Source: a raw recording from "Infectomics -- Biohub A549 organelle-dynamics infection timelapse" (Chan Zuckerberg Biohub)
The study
Live A549 human lung adenocarcinoma cells carrying fluorescent reporters were imaged in 3D over time on Mantis, a combined label-free and light-sheet microscope. With this marker, the archive holds 9 uninfected fields (well A2) and 45 fields of Zika virus infection at MOI 5 (five other wells).

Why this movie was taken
It is one of the uninfected control fields, with no virus or vehicle added, for comparison with the infected wells. It was not selected for any event and may be uneventful. Left: fluorescence, green = SEC61B (endoplasmic reticulum), magenta = pAL17 (viral infection reporter). From general knowledge, not the record, such flavivirus sensors are anchored in the endoplasmic reticulum and move into the nucleus once cut by the viral protease. Right: label-free phase of the same field, one plane. 57 frames, 30 min apart, from 5 to 33 h after the other wells were infected; 0.260 µm per pixel. Nine frames are empty and shown black. Fluorescence is a projection that may not span the whole cell depth, at gamma 0.7 and fixed contrast; the brightest parts can saturate. Bleaching, drift and focus are uncorrected. Fields of this well may overlap.

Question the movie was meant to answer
Without virus, how do the cells, the endoplasmic reticulum marker and the infection reporter look and behave over this period, and does anything change?

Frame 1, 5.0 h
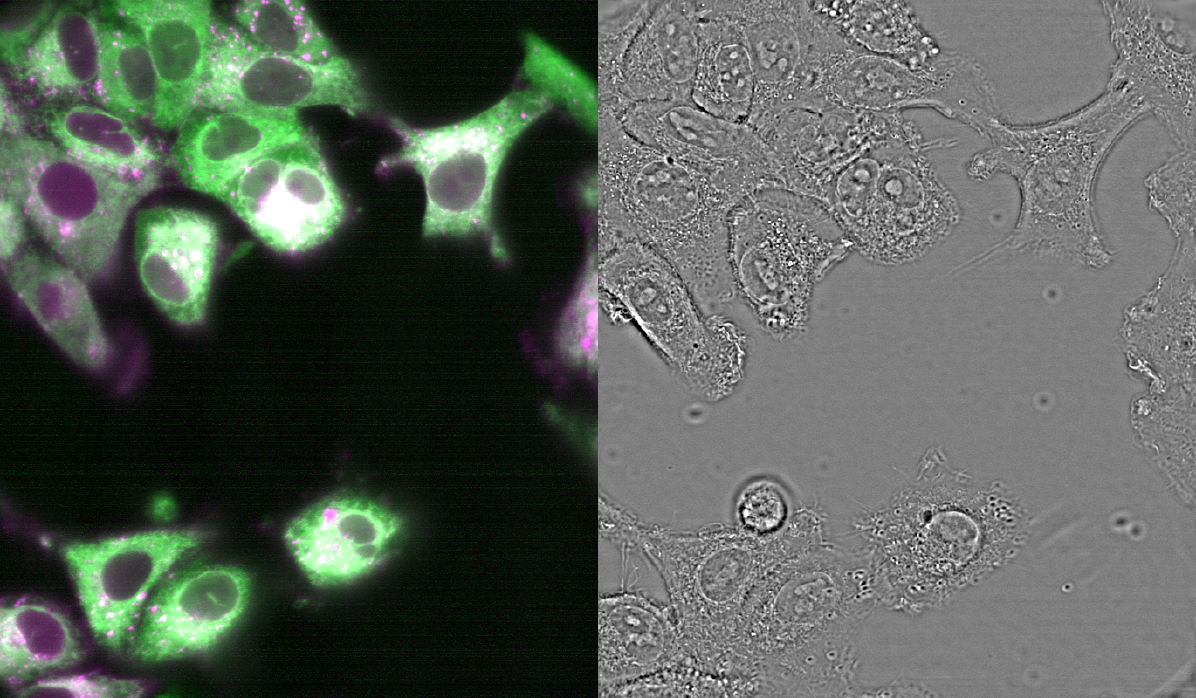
These A549 cells, an epithelial line from human lung adenocarcinoma, are spread in loose islands around bare substrate, which leaves them room to migrate and divide. SEC61B belongs to the translocon, the channel that passes new proteins into or across the endoplasmic reticulum membrane. It marks a reticulum that is dense around each nucleus, continuous with the nuclear envelope seen as a thin rim, and thinner toward the lamellae that phase shows reaching farther out. Expression differs greatly between neighbours.

The pAL17 sensor should stay tethered to this membrane until a flavivirus protease releases it to the nucleus; a similar sensor did not move there in uninfected cells [PMC9640912]. With no virus here, the field tests that baseline. pAL17 largely overlaps SEC61B but also collects in puncta, perhaps lysosomes or reporter aggregates. The measured nuclei carry diffuse pAL17 at about 0.6 of the level in surrounding cytoplasm, so none concentrates it. It stands out in several, notably in the left island, mainly because SEC61B is nearly absent there. Out-of-focus light or a little untethered reporter could supply it. A nucleus brighter than its cytoplasm would be the sign of cleavage.

Most cells look healthy, flat and attached, with clear nucleoli. One cell at the island's edge appears binucleate, with a saturated mass of both markers beside its nuclei, possibly crowded membrane or overexpressed protein. A rounded cell by the lower group could be mitotic or dying; one frame cannot say.

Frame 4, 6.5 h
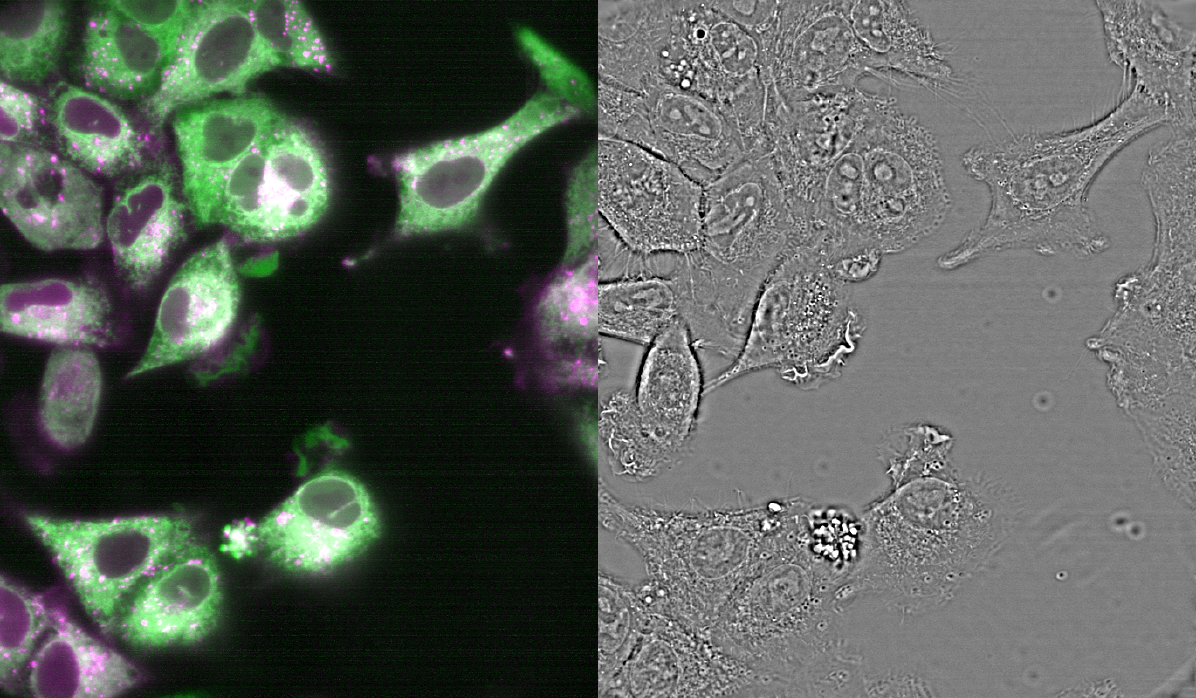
One cell died, and a neighbour probably began to divide. The rounded cell by the lower group broke into a cluster of refractile beads by 6.0 h, each carrying SEC61B, pAL17 or both. This resolves the earlier doubt in favour of death, most likely apoptosis, here without virus.

In the left island, a large cell kept a round nucleus until 6.0 h, holding little SEC61B and pAL17 at about 0.6 of the cytoplasmic level. By 6.5 h that nuclear outline is gone, dark patches remain within diffuse signal, and phase shows the cell pulling in and leaving retraction fibres. Nuclear envelope breakdown would explain this: ER and cytoplasm carrying both markers enter the former nuclear space while condensed chromosomes exclude them. The nucleus was dimmer in pAL17 than its cytoplasm beforehand, so the change does not require release of a nuclear store.

Elsewhere, migration dominates. The granular edge cell contracted at 5.5 h, then respread as a spindle with a ruffling margin, and the bridge between the island and its stretched neighbour detached. Other nuclei stay dimmer in pAL17 than their cytoplasm.

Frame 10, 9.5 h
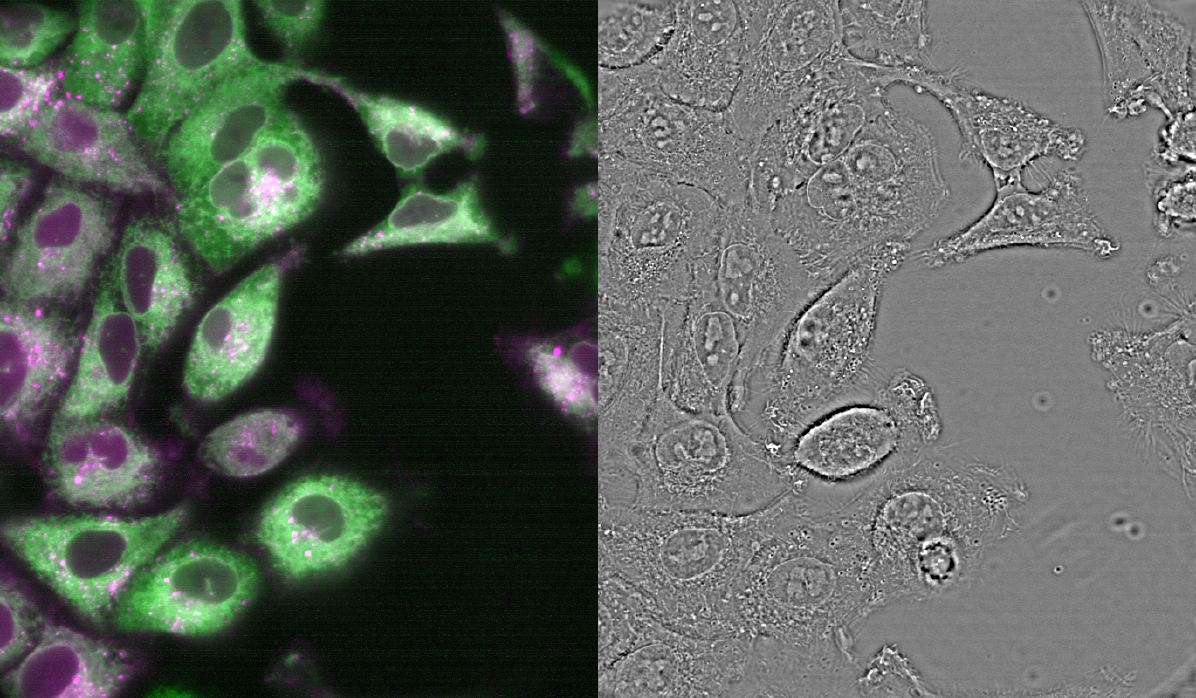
The stretched cell beside the island divided, showing that this uninfected culture is cycling normally. It kept its nuclear rim until 7.0 h. By 7.5 h it had pulled in, the rim was gone and dark patches, probably chromosomes, excluded the markers. Two daughters joined by a thin bridge followed at 8.0 h. They respread without full rounding, and SEC61B again outlines both nuclei by 9.5 h, as ER membrane rebuilds the envelope. At the right edge, two blebbing bodies at 9.5 h are probably another new pair.

In the left island, the cell that had lost its nuclear outline is replaced by smaller cells. One has a small, weakly outlined nucleus at 7.0 h and a larger, clear one by 8.0 h. This supports division, though its sister is hard to trace. Its nuclear pAL17 is back near the level before mitosis and still no brighter than the surrounding ER, so the envelope has closed without drawing the reporter in. The nucleus looks filled because SEC61B is excluded from it more strongly.

The dead cell's beads shifted onto the adjacent cell, lost detectable fluorescence by 7.0 h and compacted beside its nucleus. That cell may have engulfed them, although they could simply lie on top. The phase-bright oval cell crawled toward the lower group behind a ruffling front.

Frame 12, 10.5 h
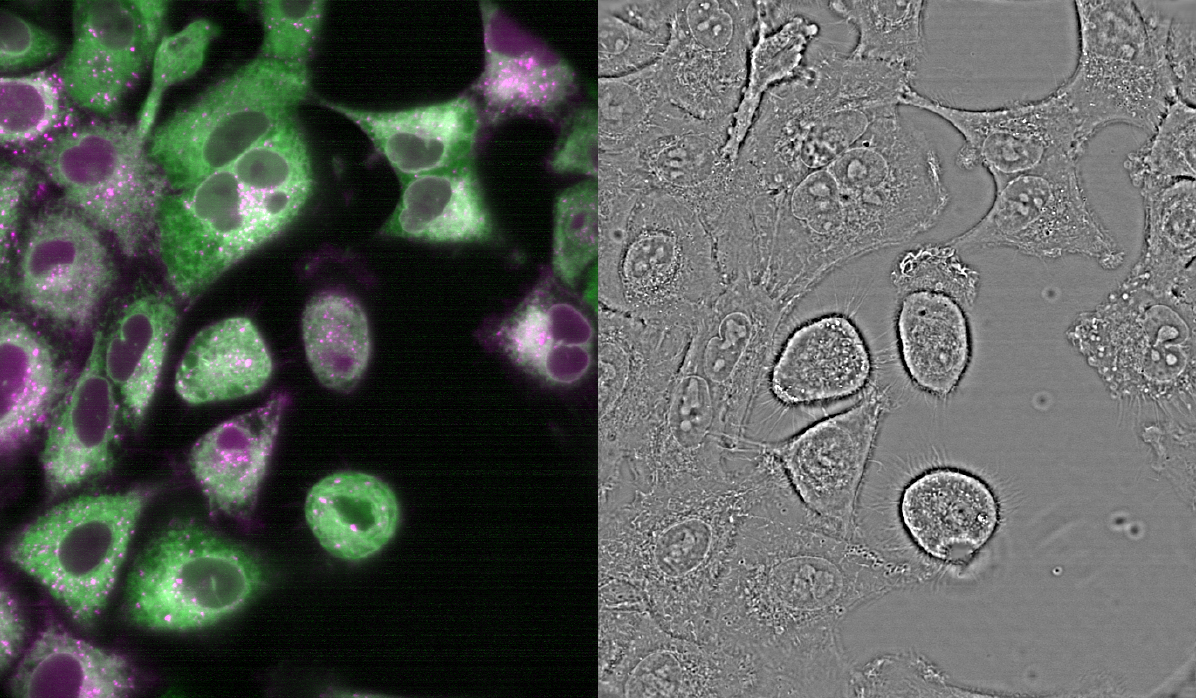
Three more uninfected cells appear to be entering or passing through mitosis, so growth continues at baseline. The clearest is the lower cell carrying the dead neighbour's remains. Its nucleus, rimmed by SEC61B and indented beside the remains at 10.0 h, is replaced at 10.5 h by a dark, irregular gap in a rounded cell held by retraction fibres, probably chromosomes and spindle excluding ER. The remains stayed attached throughout, which favours engulfment without proving it.

At the top, a large cell lost its nuclear outline by 10.0 h, then shrank to a compact, tailed body, perhaps one daughter. The former spindle cell rounded last and lost its visible nucleus; mitosis is likely, but a nucleus out of focus remains possible.

Elsewhere, the phase-bright oval cell turned away from the lower group behind its ruffle, and a pAL17-rich neighbour with a lobed nucleus crawled into the vacated gap. The earlier daughters drew side by side and flattened, and a cell spreading in from the opposite side now touches them. Interphase nuclei still hold less pAL17 than their cytoplasm, at about 0.6 of it, so none shows the concentration expected of a cleaved sensor.

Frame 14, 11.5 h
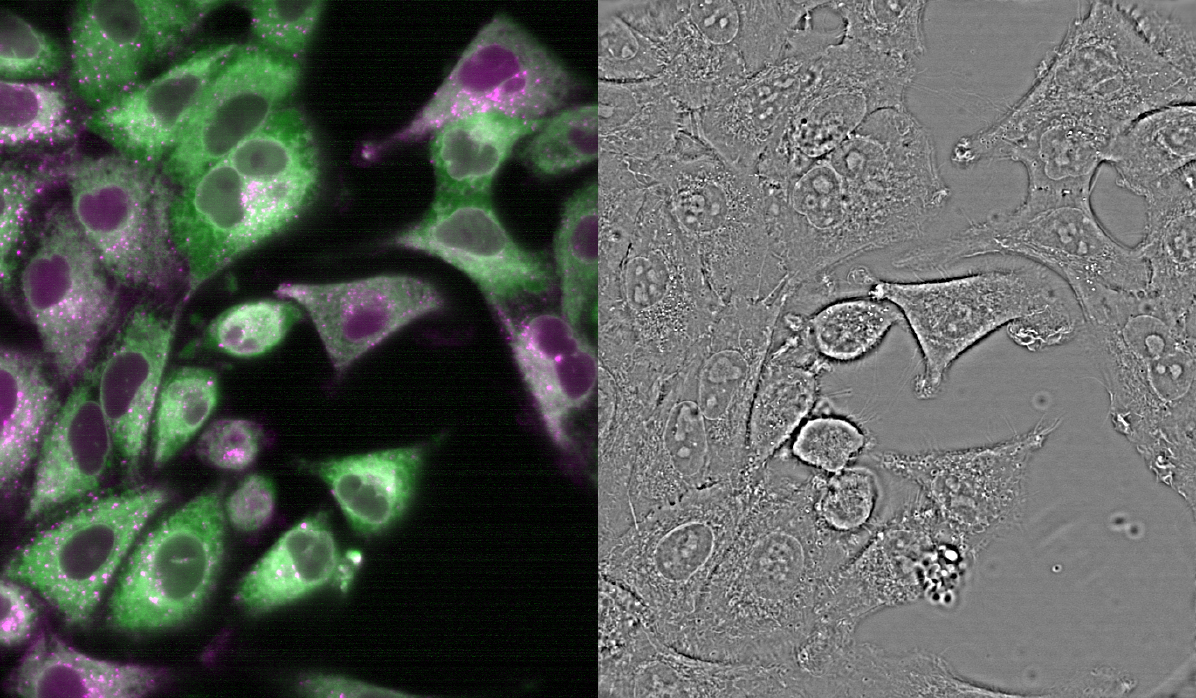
Three uninfected cells completed division this hour. The former spindle cell had become two round daughters by 11.0 h and the cell carrying the remains two angular ones, confirming that both were in mitosis. By 11.5 h SEC61B rims lobed or compact nuclei in these pairs, as ER membrane rebuilds the envelopes and the cells respread. The pAL17-rich cell that had entered the gap went further: nucleus intact at 10.5 h, round with both markers dispersed at 11.0 h, two small cells at 11.5 h. Its nucleus was dimmer in pAL17 than its cytoplasm beforehand, so the loss of outline fits envelope breakdown letting ER and cytoplasm into the nuclear space, not the emptying of a nuclear store.

The remains stayed with one daughter. Bright SEC61B-positive fragments beside it at 11.5 h may be the old remains refocused, or newly shed blebs, which weakens the engulfment idea.

The tailed cell at the top respread with a rimmed nucleus, consistent with a daughter. The ruffling oval cell flattened into a triangle, while the right-hand binucleate-looking cell spread toward the earlier daughters, partly closing the gap.

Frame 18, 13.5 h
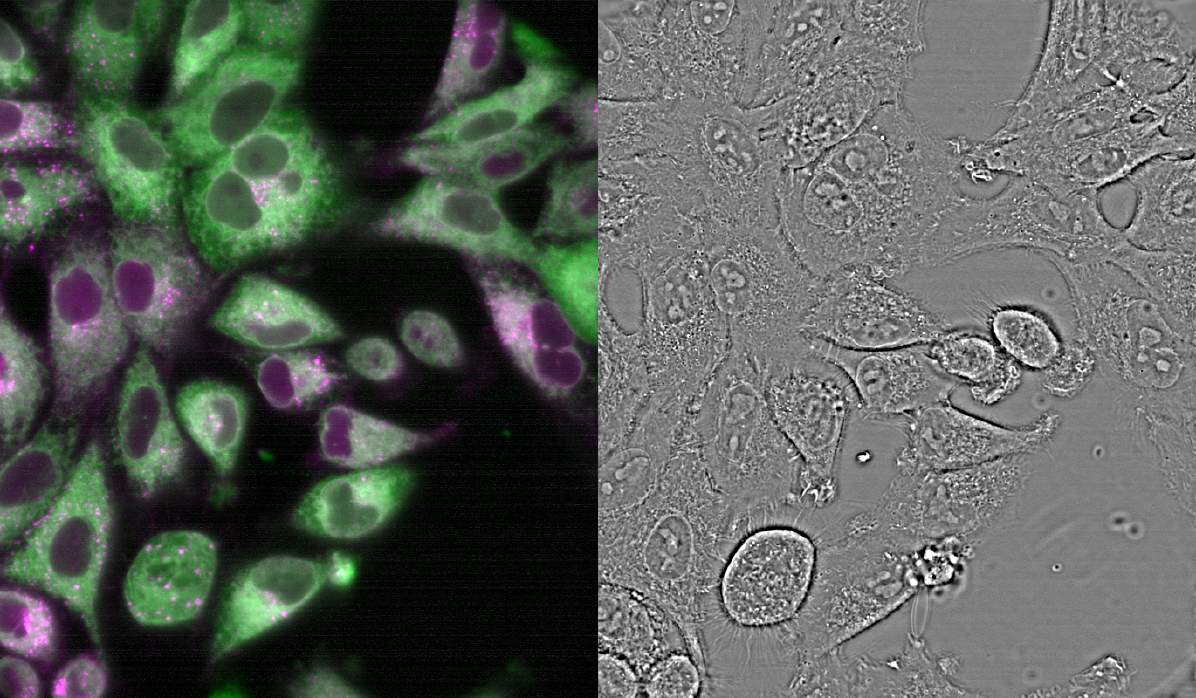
Division continues at a brisk pace in this uninfected field. The triangular crawler rounded by 12.0 h and became two daughters by 12.5 h, still compact at 13.5 h. At the upper right, the pAL17-rich cell kept its nucleus until 12.0 h, rounded with dispersed pAL17 and a dark centre at 12.5 h, and gave way to a smaller cell, probably a daughter, with a visible nucleus. A pair at the lower edge probably formed the same way.

The large lower cell had a thin SEC61B-positive line across its nucleus, probably an envelope fold. Its nucleus was intact at 13.0 h, but by 13.5 h the cell was round on retraction fibres, with dark gaps where chromosomes probably exclude ER: mitotic entry within 30 min.

The two daughters of the gap-filling cell give the clearest reporter test. At 11.5 h their nuclei could hardly be told from the cytoplasm; by 12.5 h they are sharply outlined because SEC61B has dropped inside them. Nuclear pAL17 did not rise. It fell to roughly half to three quarters of nearby cytoplasm, and lower still by 13.5 h. The newly enclosed nuclei therefore lose ER and do not take up reporter, which argues against a sizeable free fraction carrying a nuclear import signal.

The SEC61B-bright fragments remain at the cell's tip, favouring surface attachment over engulfment.

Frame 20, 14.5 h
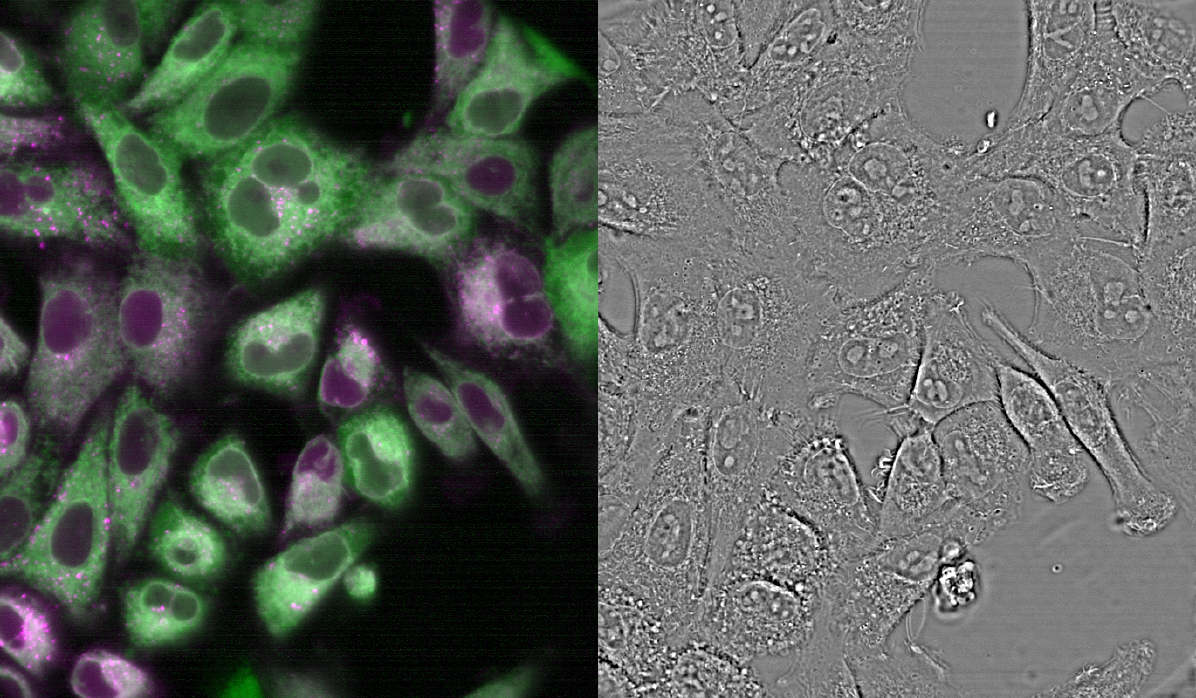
The large lower cell finished dividing, going from a rounded mitotic cell at 13.5 h to two daughters by 14.0 h. By 14.5 h both are flattening. SEC61B outlines a small compact nucleus in one and at least two rounded compartments in the other. These could be lobes of one nucleus still settling after envelope reassembly, or separate nuclear bodies.

The former triangular crawler's daughters left mitosis unevenly: one was already a spindle at 14.0 h while its sister was still round. Both are now elongated, with ruffling fronts over bare substrate, so motility returns within about an hour or two. Their nuclei, hard to see at 13.5 h, are now clear ovals. Signal over them has fallen in both markers as the cells thinned, SEC61B more than pAL17, which fits ER clearing from the nuclear space rather than uptake of the reporter.

A cell at the left edge rounded at 14.0 h and probably divided. The gap-filling cell's tailed daughter retracted its tail, briefly touched its sister, then moved away with a folded nucleus.

The SEC61B-bright fragments now sit apart from the cell body, further weakening engulfment.

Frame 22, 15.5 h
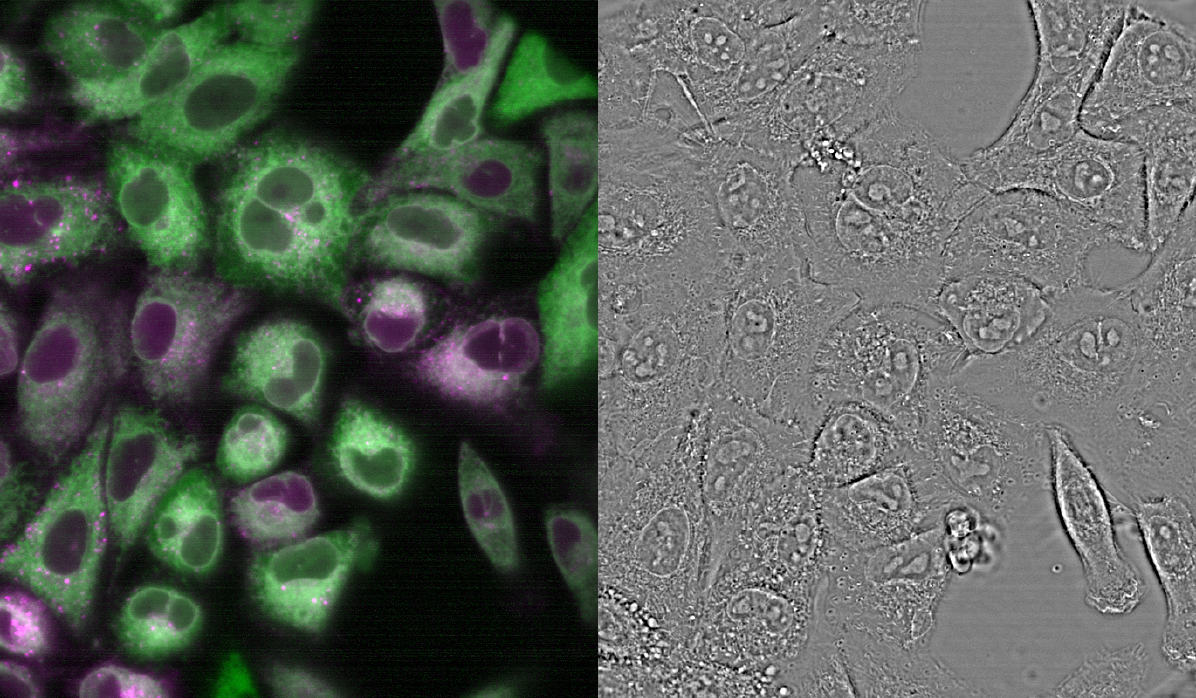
Migration and nuclear remodelling dominated this hour in the uninfected field, and I see no clear new division. The crawler's two daughters separated. The longer one moved off toward the edge, its rear drawn into a thin tail at 15.0 h, while its sister became a spindle with a ruffling front. The gap-filling cell's pAL17-rich daughters also parted, one spreading a thin lamella around ER packed beside its nucleus.

In the right-hand cell called binucleate-looking, the SEC61B line across the nucleus is interrupted, which favours one nucleus deeply folded by its envelope over two. The lower daughter with a small compact nucleus now has a larger, lobed one, consistent with post-mitotic nuclear expansion. A nearby cell contracted by 15.5 h, but nucleoli remain visible, so mitotic entry is not established.

The dead cell's beads touched the neighbour's tip again while their SEC61B signal faded, through protein loss or defocus. The daughters' nuclei remain dimmer in pAL17 than the ER beside them, so hours after division the sensor still shows no build-up in the nucleus.

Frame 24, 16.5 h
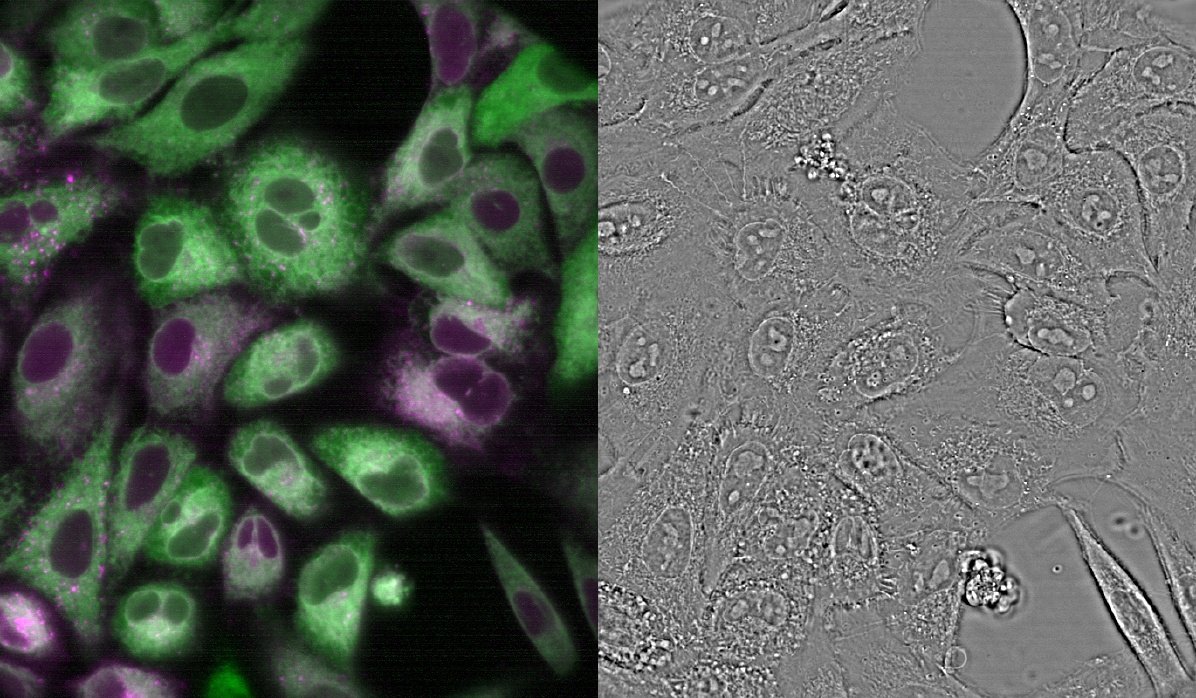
Nuclear reshaping during migration dominates this hour, with no clear new division. The pAL17-rich cell that had contracted keeps its nuclear rim and nucleoli throughout. It moves against the folded-nucleus neighbour, leaving retraction fibres, so its contraction was crawling rather than mitotic entry. In that neighbour, the SEC61B line shrinks to a short remnant within one notched nucleus, which favours an envelope infolding that is relaxing, although a shift in focus could add to this.

Among the lower cells, one nucleus with little SEC61B goes from broad to two narrow lobes as its cell narrows. A SEC61B-rich neighbour elongates by 16.0 h, then broadens. Cytoskeletal forces on pliable nuclei are a probable cause. The spindle-shaped crawler keeps moving outward and thins behind its front.

The dead cell's beads are strongly SEC61B-positive again, so their earlier fading was mostly defocus or rearrangement, not protein loss. Nuclear pAL17 stays at about half the cytoplasmic level, so the sensor remains uncleaved by this measure.

